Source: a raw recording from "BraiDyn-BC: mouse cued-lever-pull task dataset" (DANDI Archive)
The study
A shared collection of cortex-wide calcium imaging and behaviour in 25 mice over 15 training sessions. Water-restricted, head-fixed mice learn to pull a lever with the right forelimb within 1 s of a tone and hold it for water.

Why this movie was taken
One of many routine recordings, not chosen for what it shows. Awake male VG1-GC#116 (VGluT1-Cre::Ai162, 103 days), training day 2; GCaMP6s in excitatory neurons, population signal, not single cells. Dorsal cortex through intact skull: olfactory bulbs top, visual cortex bottom, left hemisphere left. Left panel: blue-excited fluorescence, fixed contrast. Right panel: blue minus violet dF/F (blood-flow correction; some vessel signal may remain) against each pixel's 25th percentile in this clip, black -3.7% to white +20.2%; brighter = more active. Nine raw frames (30 Hz) averaged per frame, about 0.3 s each; 0-59.4 s from a longer session. No bleaching correction; spatial scale not recorded. Tones (0.2 s) followed by successful pulls at 3.9 and 46.5 s; water at 4.3 and 47.0 s. Longest lever pulls 4.3-11.8 and 47.0-50.6 s, with many shorter pulls between and after; licks 3.9-6.3, 7.0-10.1, 46.7-50.3 s and in short bouts elsewhere. Load-sensor movement was also logged.

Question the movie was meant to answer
How does activity across the dorsal cortex relate to tone, lever pulls, licking, reward and body movement early in training?

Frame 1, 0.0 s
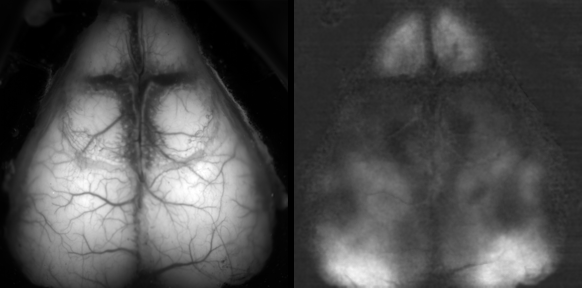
The dorsal cortex of an awake mouse is seen here through the skull as a sheet of linked areas: olfactory bulbs in front, then frontal motor cortex, somatosensory cortex and, at the back, visual cortex. VGluT1-positive excitatory neurons carry GCaMP6s; when they fire, calcium enters through voltage-gated channels and the sensor's fluorescence rises, then decays over roughly a second. Each pixel pools many cell bodies, dendrites and axons, so this reports population activity that lags and smooths spiking. In other mouse studies, sensory areas and motor cortex exchange signals through long-range and callosal axons, and movement and arousal engage much of the sheet. The test is how a tone, a right-forelimb pull, licking and water recruit these areas on day 2, when the association is probably still weak.

The tone is almost 4 s away, yet the cortex is not silent. Visual cortex is most active, on both sides, the olfactory bulbs are moderately raised, and patches of somatosensory cortex are slightly elevated, while frontal motor areas lie near their low baseline. The symmetry suits shared input or callosal coupling. Visual drive, arousal or spontaneous activity could explain the posterior signal, and sniffing the bulbs; one frame cannot decide. Faint vessel traces warn of residual blood-flow signal.

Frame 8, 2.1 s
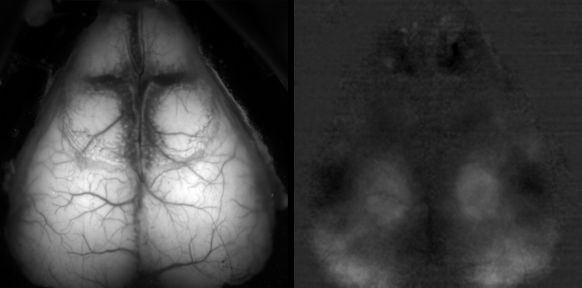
The cortex is settling into a quieter state before the tone, but its areas do so on different schedules. Visual cortex was already declining by 0.6 s and is now only modestly raised. Meanwhile a paired, rounded medial somatosensory field, probably hindlimb and trunk cortex, became more active until about 0.6 s, stayed raised to about 1.5 s, then faded. This field still stands out on both sides, while lateral somatosensory cortex, probably including the whisker area, has fallen to a low level. The opposite early trends argue against a uniform optical drift.

Excitatory firing probably dropped, letting pumps clear calcium and GCaMP6s release it; the sensor's slow decay stretches the decline. The lever was moved briefly at 0.1 s, about half a second before the body field peaked, so a small limb or postural movement could have driven it through both thalami, with callosal axons aiding symmetry; spontaneous activity fits too. The olfactory bulbs fell from raised to partly below baseline, perhaps as sniffing-related input waned, although the dark vessel-like patch suggests imperfect blood correction.

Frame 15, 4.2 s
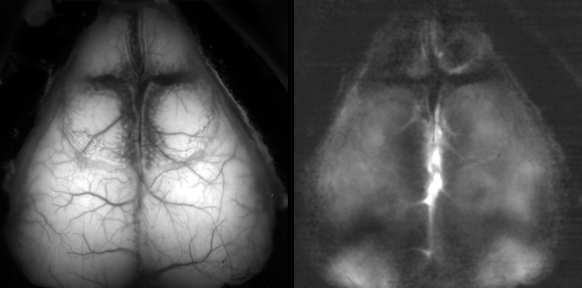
The cortex switches from quiet to broadly active around the tone, but some areas move first. The medial body field fades by about 3.0 s, its left half before its right. Lateral somatosensory patches, probably whisker or face cortex, then rise on both sides by 3.6 s, as does visual cortex. These precede the tone, so whisking, arousal or a small movement is likelier than hearing. The olfactory bulbs dip well below baseline, then rebound, perhaps with altered sniffing, though blood signal could contribute.

By 4.2 s, frontal motor and somatosensory cortex have risen in both hemispheres, while a band in front of visual cortex stays low. Tone, licking, pull and water nearly coincide, so their contributions cannot be separated. A right-forelimb command alone would favour left cortex; the near symmetry suggests licking, posture and neuromodulatory arousal.

The strongest midline signal follows the sagittal sinus and its branching veins: probably movement-related venous blood or brain displacement, not neuronal firing.

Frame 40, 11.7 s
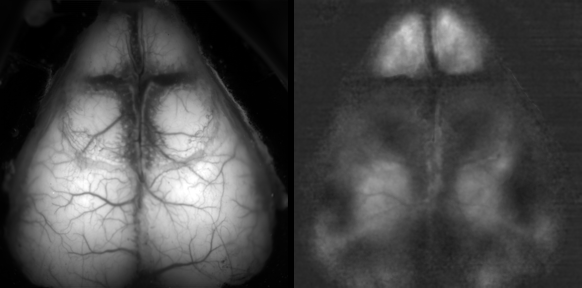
After the reward, the broad activation separates into areas with different timing. Visual cortex peaks at 4.8-5.1 s, half a second or so after water, then fades. Paired anterolateral frontal fields stay active, are strongest near 9.6 s during the second lick bout, and drop by 11.7 s, after it ends. The lever is still held, so they follow licking better than the pull. In other mice a frontal tongue-jaw area is needed for directed licking (PMC6859494).

The medial body fields stay raised on both sides throughout the hold, probably through sustained postural and limb feedback. They are not fully symmetric: from about 6.3 to 8.1 s the lateral rim of the left field, near forelimb cortex, runs 5-6 percentage points above its right counterpart, and the gap closes to about 2 by 9.0 s. Right-forelimb command or feedback would favour this side, although the bias does not last the whole hold.

Lateral somatosensory cortex, probably whisker area, falls to near or below baseline by 6.6 s and partly recovers by 11.7 s. Reduced whisking, inhibition or undercorrected blood could explain this.

The olfactory bulbs dip deeply at 4.8-5.4 s, then become the most active region, perhaps with sniffing. The sinus signal partly shares their early swings, suggesting movement or blood contributes, but it is weak when the bulbs peak.

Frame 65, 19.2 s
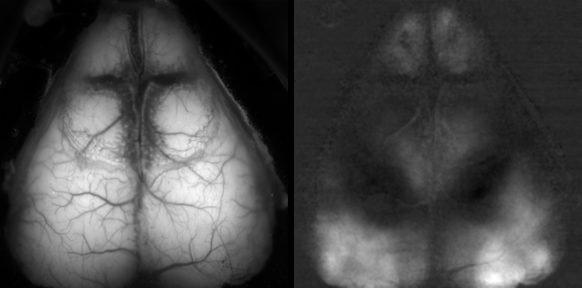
With no tone or reward in this interval, the cortex still follows the mouse's own lever and lick movements, then turns to a visually dominated state. The medial body fields remain strong at 12.9 s because the lever, released at 11.8 s, was pulled again from 12.1 to 13.1 s; they fade by 14.1 s, about a second after that release. This supports the earlier link between lever use and body-field activity.

A somatomotor episode begins at 14.7 s, as licking resumes (14.5-15.2 s) and the lever is pulled (15.0-17.0 s). The sagittal sinus flares most at this onset, so blood or displacement inflates the first rise, but anterolateral frontal cortex goes on climbing to 15.9 s after the flare has dropped, which favours firing. Body and left posterolateral cortex peak at 16.8-17.4 s with the olfactory bulbs, when frontal activity is already falling.

Frontal activity is gone by 17.7 s and the body fields by 18.6 s. By 19.2 s, visual cortex is strongly active in both hemispheres and medial frontal cortex is modestly raised, while the body fields fall below baseline. In mice, secondary motor cortex sends axons to visual cortex (PMC6218457), so shared recruitment is plausible; withdrawn somatomotor drive would explain the opposite swing.

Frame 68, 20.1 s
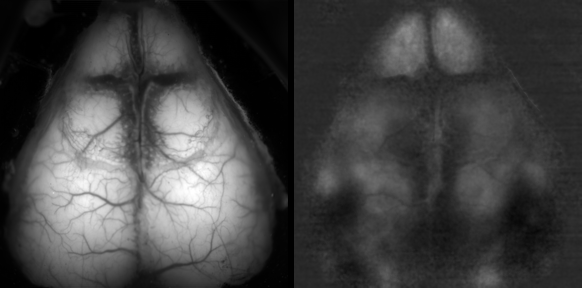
The cortex flips within a second from its visually dominated state to a somatomotor one as the mouse starts to lick (19.4-19.9 s) and pull the lever (19.6-20.7 s). Visual cortex loses about half its signal on both sides by 19.5 s and most of it by 19.8 s, just as the sagittal sinus and its veins flare. GCaMP6s half-decays in neurons of other transgenic mice average about 0.4-0.5 s with wide spread (PMC4177405), so an abrupt fall in firing could nearly account for this, with blood or displacement perhaps adding to it.

The medial body fields, below baseline at 19.2 s, are rising by 19.5 s and are clear on both sides at 19.8 s. They hold while the sinus fades, which favours neuronal firing, probably from limb or trunk feedback. Anterolateral frontal cortex, small far-lateral patches (perhaps face cortex) and the olfactory bulbs also rise, consistent with licking and sniffing. Medial frontal cortex fades just after visual cortex, supporting their earlier pairing. Posterolateral cortex sinks below baseline, through inhibition, lost drive or residual blood signal. The left body field's lateral rim slightly exceeds the right's, a weak hint of right-forelimb use.

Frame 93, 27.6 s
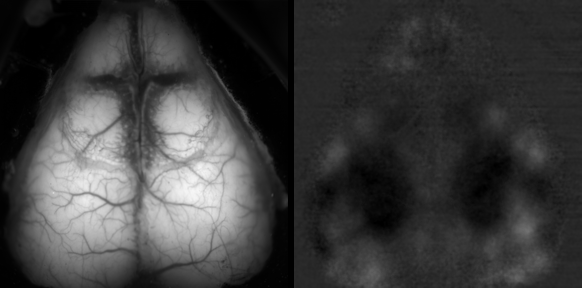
The cortex runs through another full somatomotor cycle without tone or reward, this time with self-initiated licking (24.2-25.2 s) and lever pulls (24.6-25.7 and 26.0 s), so the mouse's own movement engages these areas as the task does. The earlier episode wanes by 21.3 s in frontal cortex and by 22.5 s in the body fields, which reach a deep trough by 23.7-24.0 s, a spell without lick or lever contact, while weak far-lateral strips rise.

At 24.3-24.6 s frontal, lateral face and body areas jump together on both sides as the sinus flares, so part of that first step may be blood or displacement. By 25.2 s the flare has gone while frontal and face activity is still growing, favouring firing. Visual cortex peaks briefly at 24.9 s. Frontal activity falls first; the body fields persist at 26.4 s, alongside medial posterior bands (probably retrosplenial cortex), before sinking again by 27.6 s with the lever at rest. Stillness is therefore a simple account of the troughs, though inhibition or undercorrected blood could deepen them.

The olfactory bulbs are below baseline at 25.2 s and peak at 26.4 s, so sniffing may follow the movement. At 21.3 and 26.4 s, each just after a pull, the left body field exceeds the right, consistent with right-limb feedback.

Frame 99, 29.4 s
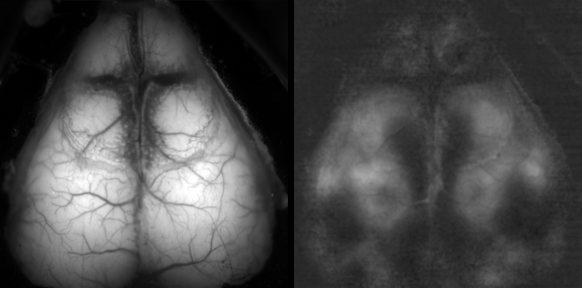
The cortex again moves from a visual state to a somatomotor one, as at 19-20 s, and again the switch comes with licking (28.4-29.3 s) and a lever pull (28.9-29.4 s) rather than a tone or reward. Visual cortex rises first, far more in the right hemisphere, by 27.9-28.2 s, while the body fields stay well below baseline. Stronger left-eye input or a local spontaneous event could explain this asymmetry.

The sagittal sinus and its veins flare at 28.5 s as licking starts, probably because movement shifts blood or brain. Anterolateral frontal, far-lateral face and body cortex all climb in that same step; the body fields only look later because they start from a trough, and they are clearly active by 29.1 s. By then the flare has mostly faded, which favours firing, perhaps driven by limb and trunk feedback. Their centres are dimmer than their rims, so neighbouring body-part zones may be unequally engaged, or the earlier trough may persist there.

Visual cortex has faded and medial frontal cortex is low. The left body field is brightest anterolaterally, near forelimb cortex, at about 10% against 7% on the right. This coincides with the pull, and in other mice moving a forelimb activates the opposite forelimb cortex (PMC10097678), so right-limb feedback is a reasonable reading.

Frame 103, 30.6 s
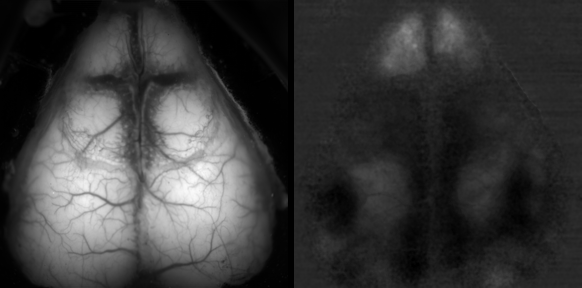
The somatomotor episode winds down in the same order as at 25-27 s, with frontal cortex first and the body fields last, while the olfactory bulbs take over. Anterolateral frontal and far-lateral face areas weaken on both sides from 29.7 s and are near or below baseline by 30.6 s. The body fields hold until about 30.0 s and are still modestly raised at the end, so limb or trunk feedback probably outlasts the motor drive. The left field's dim centre fills in by 30.0 s, which suggests neighbouring body-part zones engaged at different times; its anterolateral bright spot then fades.

Both bulbs rise steeply, peak around 30.0-30.3 s and begin to decline. The sinus signal is gone by then, so mitral and tufted cells driven by sniffing are a likely source, though blood may contribute.

Posterolateral cortex, perhaps partly whisker area, sinks into deep paired troughs. Inhibition or delayed, undercorrected blood inflow could explain them.

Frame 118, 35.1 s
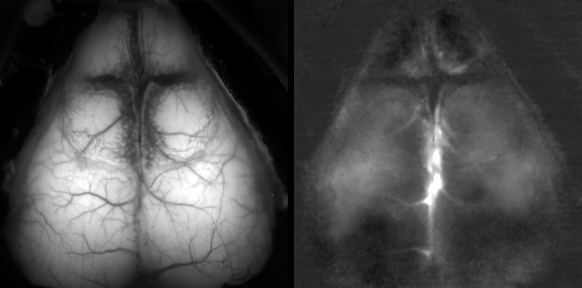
The cortex passes through a visual burst, a lull and then a new somatomotor onset, again without tone or reward. By 31.2 s, visual cortex fires strongly on both sides and medial frontal cortex rises modestly from a low level, while lateral somatosensory cortex drops below baseline. By 31.5 s visual cortex has lost almost two thirds of that signal with no sinus flare, so a flare is not needed to explain such sudden losses. The lever is pulled briefly at 31.7-32.0 s without a lick, and the body fields rise only weakly. At 32.1-32.4 s a left far-lateral posterior field and left medial frontal cortex brighten together, a one-sided form of their pairing that spares most of visual cortex.

By 33.0 s, most areas are quiet. The bulbs and body fields then sink into deep troughs, with no lick or lever contact, while far-lateral strips, perhaps face or whisker cortex, rise by 34.2 s, the left more strongly. Similar lateral rises preceded the episodes near 4 and 25 s, perhaps because whisking or arousal starts first.

By 35.1 s, frontal and lateral somatosensory cortex are broadly active on both sides as licking starts (34.8 s) and the lever moves, but the intense sinus and vein flare means blood or brain displacement inflates part of this rise.

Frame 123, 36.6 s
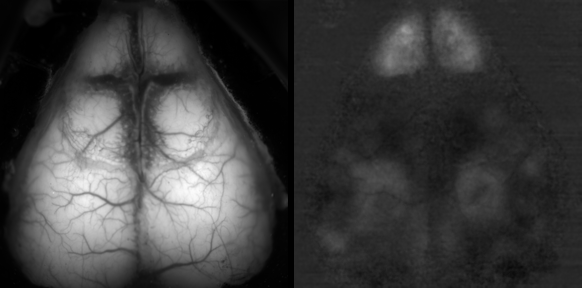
The somatomotor episode matures and then winds down in the familiar order, frontal cortex before the body fields, with the olfactory bulbs taking over. Frontal and lateral somatosensory cortex hold or strengthen at 35.4 s while the sinus signal falls, so much of the rise at onset was probably firing rather than blood or displacement. By 35.7 s, anterolateral frontal cortex forms paired arcs around a low medial frontal zone, and the body fields emerge behind. Licking stops at 35.4 s and the lever is released at 35.9 s. The arcs are nearly gone by 36.3 s, while the body fields linger weakly at 36.6 s, so each fades about a second after its likely partner movement, consistent with limb or trunk feedback and slow sensor decay.

The left body field is again brightest anterolaterally, while the right keeps a dim centre. The bias falls within the 35.2-35.9 s pull, which suits right-forelimb feedback but does not prove it.

Both bulbs switch from a trough to raised between 35.4 and 36.0 s, then climb. Renewed sniffing is plausible, but so abrupt a reversal may include recovery from displacement or blood change.

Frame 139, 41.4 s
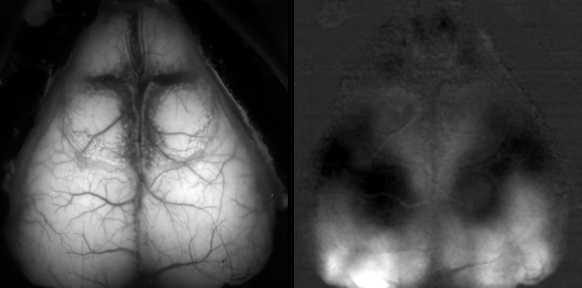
The cortex passes through a small lever movement and two visual bursts, again without tone or reward. By 37.5 s, the bulbs and left body field sink below baseline, while far-lateral patches and small posterior foci on the right become active. The foci flank a dark posterior zone, so they may be higher visual areas active without primary visual cortex. The sinus and its veins flare weakly at 38.1-38.4 s as the lever is pulled (38.2-39.1 s), with a single lick contact at 38.6 s. The body and lateral face fields rise to about 3% on both sides, but frontal cortex barely does, matching the near absence of licking.

Visual cortex then brightens on both sides, to about 9% at 39.6 s, with the lateral cortex of the right hemisphere and almost no medial frontal rise. This burst collapses by 40.2 s without a sinus flare. Between 40.5 and 41.4 s, visual cortex rises again, more steeply and most strongly on the left, now with medial frontal cortex. Visual firing can thus occur with or without its medial frontal partner. Somatosensory cortex, already falling by 39.9 s after the lever stops, reaches a deep trough, the left body field lowest. Its earlier start suggests that visual firing does not simply trigger the low state; lost movement drive, inhibition or residual blood signal remain possible.

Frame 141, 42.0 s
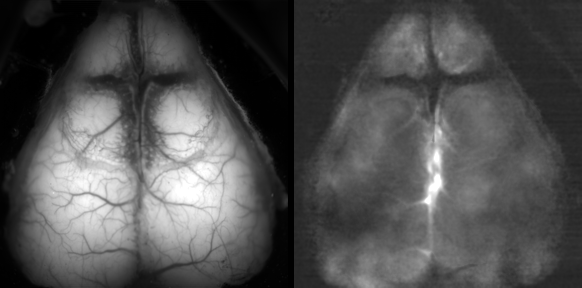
The cortex abruptly leaves its visual state as the mouse starts to lick (41.6 s) and pull the lever (41.9 s), as near 19-20 and 28 s. Visual cortex loses most of its signal on both sides by 41.7 s, just as the sagittal sinus and its veins flare. An equally fast visual loss at 31.2-31.5 s came without a flare, so an abrupt drop in firing is a sufficient explanation, though blood or displacement may add to it. The medial frontal signal blends into its surroundings.

The deep somatosensory troughs partly fill at once and are largely gone by 42.0 s. Lateral frontal and somatosensory cortex and both bulbs rise, probably with licking and sniffing. The right body field gains a small active focus while most of the left stays lower, although the left field's lateral rim is already about level with the right. At this onset there is no clear sign of a right-forelimb command.

The flare persists at 42.0 s, so much of this diffuse rise may still be optical. Whether firing underlies it depends on what remains when the sinus fades.

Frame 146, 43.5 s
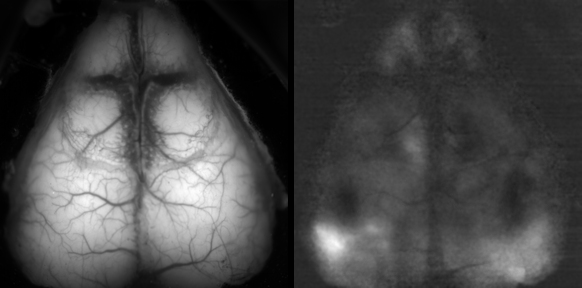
The cortex runs through a brief somatomotor episode, tied to a 0.7 s lever pull (41.9-42.6 s) and a short lick bout (41.6-42.3 s), and then returns to a visual state within about a second. As the sinus fades sharply by 42.3 s, anterolateral frontal arcs, far-lateral face patches and the right body field strengthen, so firing, probably movement-linked, underlies at least this part of the earlier diffuse rise. The left body field joins by 42.6 s, brightest laterally. Both are falling back to 2-4% by 43.5 s, about a second after the lever is released.

Visual cortex takes over before this activity has gone: it climbs on both sides from 42.9 s, and a far-lateral posterior field on the left surges to about 19% by 43.2 s, perhaps in higher visual cortex. A medial frontal focus appears with it, almost only on the left. This matching side strengthens their pairing and suggests coupling within the hemisphere rather than global arousal alone.

Paired posterolateral troughs shrink but persist. The bulbs plunge at 42.6 s and recover by 43.2 s, perhaps with altered sniffing or blood signal.

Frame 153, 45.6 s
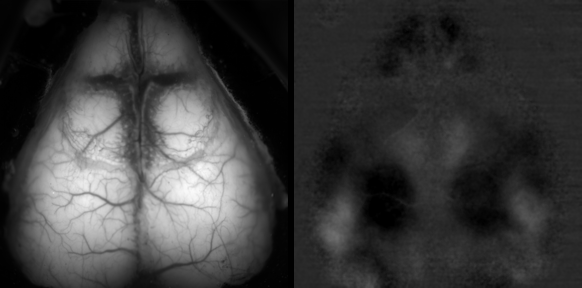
The cortex lets its visual state fade without a switch into movement, and the body fields fall silent before the second tone while the lever and lick sensors record nothing. The far-lateral left visual field and its smaller medial partners strengthen again at 43.8 s. These foci surround a dimmer centre, possibly primary visual cortex bordered by active higher visual areas. The left medial frontal focus strengthens with them and its right counterpart follows more weakly, perhaps through callosal axons. Both then wane over one to two seconds, more slowly than the abrupt visual losses near 19, 31 and 41 s, so firing here probably tapers rather than stops.

The body fields sink into deep, rounded troughs on both sides between 44.4 and 45.0 s and go on deepening to 45.6 s. A surface vessel crossing the left trough stays lighter, placing the dip in surrounding tissue. Similar troughs came in earlier pauses between movements, so missing limb and postural drive is the simplest cause, with inhibition or capillary blood as alternatives. Lateral posterior strips stay raised, perhaps auditory or temporal cortex, but the tone has not sounded. The bulbs plunge at 44.4 s and stay low, perhaps with reduced sniffing.

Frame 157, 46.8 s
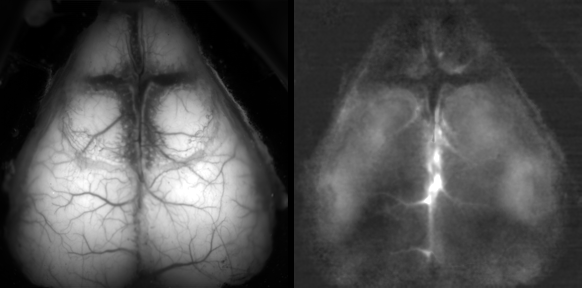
The cortex is already shifting toward a somatomotor state before the second tone, so the tone does not start the whole response. By 45.9-46.2 s, medial frontal activity moves outward into paired frontal motor fields, right first. Far-lateral patches strengthen too, and the right one begins as a ring whose dim centre fills by 46.5 s, as if neighbouring body-part zones are recruited in turn. Because they grow before the tone, whisker or face cortex now seems likelier than the auditory cortex I suggested. A similar rise preceded the first tone, so whisking or arousal may come first.

After tone onset, frontal and lateral somatosensory cortex strengthen broadly on both sides, without a distinct auditory focus. The sinus and veins flare most at 46.8 s, as licking begins, so movement-related blood or displacement inflates this rise.

The body-field troughs persist through 46.5 s, then largely fill during the flare, as do the bulbs' dips; this is not yet clear evidence of firing. The near symmetry still hides any right-forelimb command.

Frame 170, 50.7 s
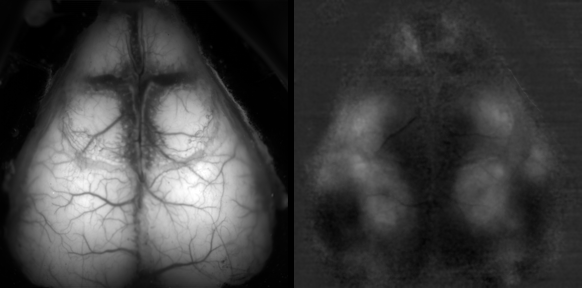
The cortex repeats the sequence that followed the first reward, which supports a reproducible response to this event. As the sinus flare fades by 47.4 s, frontal and somatosensory activity remains, so firing probably underlies part of the earlier rise. Visual cortex surges on both sides at 47.4-48.0 s, soon after water, while medial frontal cortex sinks below baseline. This differs from most of the spontaneous visual bursts and suggests a different drive, perhaps reward-related arousal or visual input. Both bulbs plunge and recover by 48.6 s, as around the first reward; licking may interrupt sniffing, but blood signal could contribute.

Visual cortex then fades and paired posterolateral troughs deepen, while the body fields emerge and strengthen to about 49.8-50.1 s during the hold, fitting sustained limb and postural feedback. In this part of the hold the left field's lateral rim runs up to 5 percentage points above the right, as in the first hold, which fits right-forelimb feedback. Anterolateral frontal cortex is still strong at 50.7 s, just after licking and the pull end, so this trial cannot separate them. The body fields are then weakening, but a bright spot still marks the left field's anterolateral edge, with a weaker counterpart on the right.

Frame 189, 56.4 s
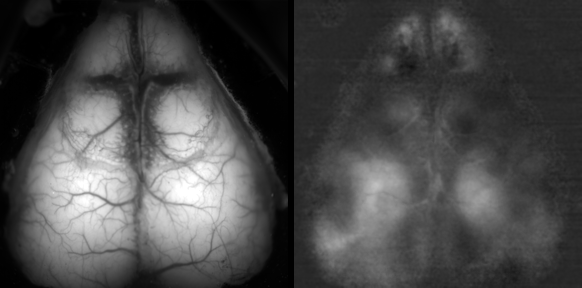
The cortex ends the reward response and then runs two body-centred episodes without a tone or reward, both tied to lever pulls. The body fields fade by 51.3 s, about a second after release, as they did after earlier pulls. Left lateral frontal and forelimb or face cortex stays more active than the right through 51.6 s, so feedback from the right forelimb is possible, though orofacial movement is too.

The lever is pulled again from 51.6 to 52.6 s, now without licking. The body fields return on both sides at 51.9 s and strengthen by 52.5 s while frontal activity keeps falling, then vanish by 53.4 s as the bulbs wane from their peak. This is the clearest sign yet that frontal cortex follows licking while the body fields follow lever and limb movement.

At 54.3 s the sinus flares with a new lick bout (54.3-54.8 s), and by 54.6 s, as the lever moves (54.6-55.1 s), the bulbs plunge and lateral cortex rises diffusely. As the flare fades the body fields emerge, already clear at 54.9 s, and strengthen by 56.4 s as lateral frontal activity wanes, favouring firing. The left field now joins an active posterolateral band around dimmer cortex, perhaps whisker area bordered by parietal and higher visual areas. Weak vessel signal returns, so blood may add to this late rise.

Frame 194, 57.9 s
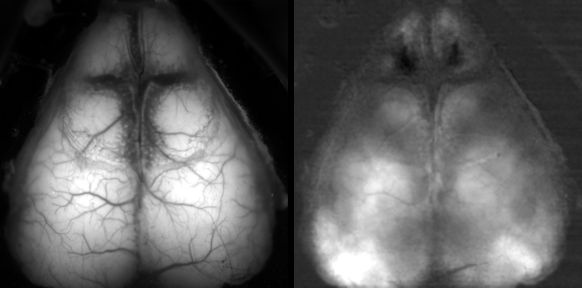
The cortex sustains its body-centred episode and adds a visual surge on top, so these states are not mutually exclusive as earlier alternations suggested. The load sensor shows strong body movement here, about twice the session average over 56-58 s, with only brief lever pulls and no licks. The body fields stay at 10-13% on both sides through 57.3 s, even as midline vessel signal vanishes. This weakens my concern that blood drove the late rise and favours continued firing from limb and trunk feedback, while anterolateral frontal cortex, without licking, stays near baseline.

Posterior activity builds along the left posterolateral band, then in a fainter right partner by 57.0 s. Visual cortex rises on both sides at 57.6 s and surges by 57.9 s, most strongly on the left, with medial frontal cortex raised. The band may therefore have been early recruitment of higher visual areas, with arousal or visual input driving the later spread.

Meanwhile the right active zone extends forward and laterally, and frontal cortex rises modestly as a new pull starts at 57.9 s. Both bulbs peak around 57.3-57.6 s, then plunge; such speed, with returning vessel and brain-edge signal, suggests displacement or blood as well as altered sniffing.

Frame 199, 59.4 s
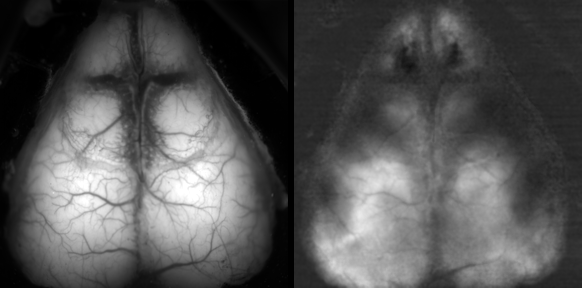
Visual and body-centred activity peak together and both remain strong to the end of the clip. Visual cortex peaks on both sides near 58.2 s, at 18-20%, the right nearly catching up with the left, then declines gradually but is still at 10-13% at 59.4 s. Without a strong sinus flare, this gradual decline looks like tapering firing read out through a slow sensor, unlike the abrupt losses near 19, 31 and 41 s.

The body fields also peak near 58.2 s, at about 15%, and hold at 11-14% to 59.4 s. Over these last two seconds the load sensor reads three times the session average, the highest of the clip, and the lever is pulled twice (57.9-58.8 and 59.1-59.3 s), so vigorous limb and trunk movement is their most likely drive. They merge with raised parietal and medial posterior cortex, while lateral somatosensory cortex dims from 58.8 s, more on the right, yet stays above baseline.

Lateral frontal cortex dims to near baseline and only medial patches persist. No licks occur, so strong body movement alone does not sustain the anterolateral frontal fields. The left body field and its lateral rim exceed the right, most clearly at 59.1-59.4 s, which could reflect the right-forelimb pull or simply asymmetric posture. The bulbs partly recover, then their posterior parts dip again.

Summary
The dorsal cortex of this mouse works as coupled, largely bilateral networks whose excitatory firing GCaMP6s reports as slow, pooled calcium signals. Its main rhythm follows the mouse's own movement. Somatomotor episodes began at about 4, 15, 20, 24, 28, 35, 42, 47 and 54 s, each with a lick bout and a lever pull, though only two of them were rewarded. Frontal, face and body areas started rising together; frontal activity then fell first and the medial body fields (probably hindlimb and trunk) outlasted it. Between movements the body fields sank into troughs (24.0, 34.5, 45.6 s), and visual cortex often burst (19.2, 28.2, 31.2, 39.6, 41.4, 43.2 s). Several bursts collapsed within 0.3 s, with or without a sinus flare.

Both rewards were followed by a visual surge within about a second and by body-field activity through the hold. At 57.9-59.4 s visual and body activity were both strong, during the clip's most vigorous movement. The sagittal sinus flared at the start of these nine lick bouts, so blood or displacement inflates the first few tenths of a second of each rise.

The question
Largely yes for movement, only partly for the task. Body-field activity tracks the load sensor closely (r about 0.9 over 2 s bins) and was never in a trough during a lick or pull or just after one. Anterolateral frontal cortex follows licking: it dropped during continued holding at 11.7 s and stayed low during a lick-free pull at 52.5 s and vigorous movement at 59.4 s, while the body fields were active. Episodes without tone or reward resemble the trials, so movement explains much of the trial response. Tone, pull, licking and water nearly coincide; no distinct auditory response appeared and lateral activity preceded both tones. The left body field's lateral rim, near forelimb cortex, exceeded the right by about 2 percentage points on average during pulls and by 5-6 early in the first hold. This fits right-forelimb use, but a recording of the same mouse a day later did not show that bias, so confidence is low. Two trials cannot show learning.

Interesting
1. Left medial frontal cortex rose with a far-lateral posterior field rather than with visual cortex as a whole (32.4, 43.2 s), even on one side, and sank during the second reward's visual surge (47.7 s). A frontal link with higher visual or parietal cortex is likely; the mechanism is not known. Map visual areas, compare seed correlations across trials with pupil and face video, then silence medial frontal cortex.

2. The body fields' sharply bounded troughs fell only in pauses between movements. Because baseline is each pixel's lower quartile in a clip full of movement, the simplest reading is lost limb and postural drive, not active suppression. Undercorrected blood could deepen them. Record spikes and interneurons there alongside a calcium-independent fluorophore.

3. Sinus flares came with lick onset here and in two later sessions of this mouse. In another mouse, which made no pulls, lick-locked face and body activity appeared with little flare, so the activity is not merely an artefact of it. Chewing and licking are strong drivers of brain movement relative to the skull (PMC12119086). In-plane shifts were negligible here, which leaves depth shifts or venous emptying. Test with GFP mice, jaw video and blood-volume imaging; the same controls, plus respiration, would show whether the olfactory bulb swings reflect sniffing.

